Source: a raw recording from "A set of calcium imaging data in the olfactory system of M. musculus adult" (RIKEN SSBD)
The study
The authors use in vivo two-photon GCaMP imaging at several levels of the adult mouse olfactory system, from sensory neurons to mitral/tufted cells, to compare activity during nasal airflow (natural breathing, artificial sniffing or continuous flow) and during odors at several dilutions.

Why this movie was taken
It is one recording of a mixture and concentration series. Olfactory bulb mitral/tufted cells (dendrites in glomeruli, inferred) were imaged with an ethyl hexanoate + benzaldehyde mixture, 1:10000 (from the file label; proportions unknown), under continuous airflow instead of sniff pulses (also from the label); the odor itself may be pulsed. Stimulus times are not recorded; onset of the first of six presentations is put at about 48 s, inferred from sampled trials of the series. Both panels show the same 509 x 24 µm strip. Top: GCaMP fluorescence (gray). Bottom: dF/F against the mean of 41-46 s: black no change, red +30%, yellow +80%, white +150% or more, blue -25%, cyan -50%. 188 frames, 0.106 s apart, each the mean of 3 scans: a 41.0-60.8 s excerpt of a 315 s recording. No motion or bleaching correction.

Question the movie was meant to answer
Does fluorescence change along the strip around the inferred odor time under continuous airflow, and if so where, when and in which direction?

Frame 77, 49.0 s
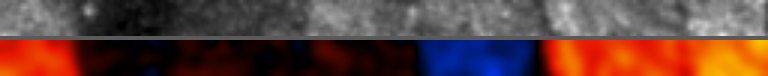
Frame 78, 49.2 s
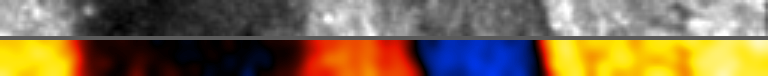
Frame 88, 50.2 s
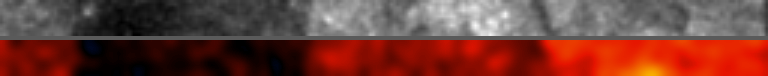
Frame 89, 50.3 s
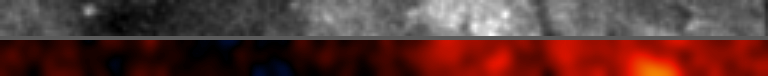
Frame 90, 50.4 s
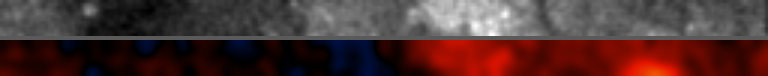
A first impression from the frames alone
One glomerulus opposes its excited neighbours in both waves, then shows OFF-like excitation as their responses collapse. Seen: this domain is about 15-20% low at 49.0-49.3 s, near or slightly above baseline at 49.5-49.6 s, low again at 49.9-50.0 s, and about 20% high by 50.2-50.4 s. It then stays weakly raised to about 51.5 s. The final reversal of about 35 points takes roughly two frames and coincides with the loss of excitation in the other responding domains. The brief recovery between the waves looks like a small version of the same release. Established: other work found that suppressed tufts usually lose glutamate input too. Inference: the odor may cut a tonic, airflow-driven sensory input that returns strongly when the odor ends; the companion recordings show this domain as the most sniff-driven. Lateral inhibition with rebound, delayed sensory excitation, or a change in flow when the odor valve switches would also fit. A late phase of 1.5 s seems long for simple rebound.

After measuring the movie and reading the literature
Smell-silenced glomerulus overshoots when neighbours' responses end
In one mouse smell-centre recording, a patch of nerve endings dims while its neighbours light up to an odor, then becomes brighter than before for about a second as their response ends; the dimming repeated in all three related recordings, but the bright phase was clear only here.

The tests that would decide the cause are missing. Odor duration was not varied, there is no blank valve trial or image of sensory input, and each movie holds one of six presentations. What follows rests on four presentations of one field.

In this strip of olfactory bulb, most glomeruli brighten in two waves about 0.6 s apart. The brightest resting domain, T, does the reverse. It darkens in the frame in which several neighbours begin to rise, returns to baseline between waves, darkens again, and climbs from -0.31 to +0.32 in three frames as the neighbours' response falls (linearised units, about 1.7 times the file's dF/F). At 50.2-50.5 s it averages +0.32, which none of 142 quiet windows reaches (maximum +0.10), and the following second averages +0.15 (maximum +0.046). The rise fills all parts of T and follows the maps of its suppression and sniff response. Movement, focus and repeated frames do not explain it.

Several measurements limit this. Other responding domains are also above baseline at that time. Removing 30% of their signal leaves T's overshoot intact, but removing all of R1 or R2 brings its first 0.4 s within noise, although the tail survives. The recovery between waves does not exceed noise.

Across movies, suppression is the solid result: 4 of 4. A late rise occurs in 2 of 2 continuous-flow movies, but survives a haze correction in only one, and the second-long tail is present in only one. In 2 of 2 periodic-flow movies T loses both sniff responses and then resumes; its slightly larger peaks in movie 20 are matched by the dark domain, so there is no T-specific overshoot.

The best reading is release from odor-induced silence, with a true rebound in this movie at about 65%. Whether silence begins in sensory neurons or bulb circuits is untested. Work elsewhere found suppressed M/T glomeruli nearly always lose glutamate input, which makes the first reader's idea plausible. A complete loss of airflow is unlikely, because the dark domain keeps a sniff rhythm during odor, but its peaks shrink too, so a partial drop remains possible. Fixed-delay excitation is also open.

The kind of event is known. Odor-inhibited juxtaglomerular neurons resume firing at odor end, 4 of 7 with rebound, and some M/T cells signal concentration decrements. What is left as new is a single whole-domain example in M/T tufts under continuous airflow. The probable source paper could not be opened and may plot it. Averaging the six presentations of the full recording would be the first test.

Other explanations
Shares below are for the late excess in the main movie.
1. Release/rebound (65%), split about equally between lateral or feed-forward inhibition and receptor-level inhibition of tonic input. Neither is tested.
2. Delayed sensory excitation at fixed delay: 12%. Against: T also recovers between the waves. Not excluded, as duration is fixed.
3. Haze or slow neighbour decay: 10%. Against in movie 19: map match, survival of a 30% correction. For: R1 and R2 are high at the same time, and full subtraction removes the first 0.4 s. In movie 17 haze could supply most of the rise.
4. Flow change at valve switching: 10%. Against: in periodic flow the dark domain keeps a sniff rhythm through the odor while T is silent, and in continuous flow it shows no significant late rise (four-frame mean +0.056, 13 of 142 quiet windows as high). Against this argument: the dark domain's sniff peaks are themselves cut during odor (movie 20: about -0.13 and -0.06 instead of +0.31; movie 18: +0.06 and +0.28 instead of +0.30), and in movie 19 it weakly follows T (r = +0.40; movie 17 r = -0.35). A partial flow drop is not excluded.
5. Motion, focus, display artefact or blood absorption: 3%.

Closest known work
PMC3578271 (opened), nearest: odor-inhibited juxtaglomerular neurons in mouse bulb resume firing at odor end, 4 of 7 with rebound above prestimulus rate; separate OFF cells follow offset across three durations. Same: inhibition then offset excitation. Differs: single juxtaglomerular cells. Left as new: one example in the M/T tufts of a whole domain under continuous artificial airflow, with sniff responses abolished in the paired periodic movies.
PMC8059884 (opened): suppressed M/T glomeruli nearly always have suppressed glutamate. The passages read do not describe an offset overshoot.
PMC6397952 (opened): some M/T cells respond to concentration decrements. Differs: unit recording, steps per sniff.
PMC11908152 (opened): suppressed beside excited M/T glomeruli; no offset rebound in passages read.
PMC3610170 (opened): apparent M/T offset responses can come from sniff bursts. Differs: natural sniffing.
PMC7335155 (opened): mixture antagonism in sensory axons; no below-baseline rebound in passages read.
Inagaki 2020 Cell Rep: citation only, not opened.

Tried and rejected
Motion, focus, duplicates, saturation: rejected. Neuropil haze as full cause: rejected for movie 19's tail, unlikely for its first 0.4 s, not rejected for movie 17. Total flow loss during odor: weakened, but a partial drop is not excluded. Overshoot hidden in periodic flow: not supported, since the dark domain's peaks rise as much in movie 20. "Most sniff-driven domain": true in absolute fluorescence only; relative sniff peaks equal those of the dark domain (about +0.30). "Slightly above baseline" in the gap, and "two frames": not supported. Could processing make it? Averaging 3 scans and light smoothing blur time by about 0.1 s and space by a few um, which softens edges but cannot create a 1 s sign change with T's outline; my undoing of gamma inflates sizes about 1.7x; the fixed 41-46 s baseline matters little, as later quiet periods (after 52.8 s) stay at or below +0.10. Excerpting to one of six presentations is the real weakness. Searches and papers without a match: checks.

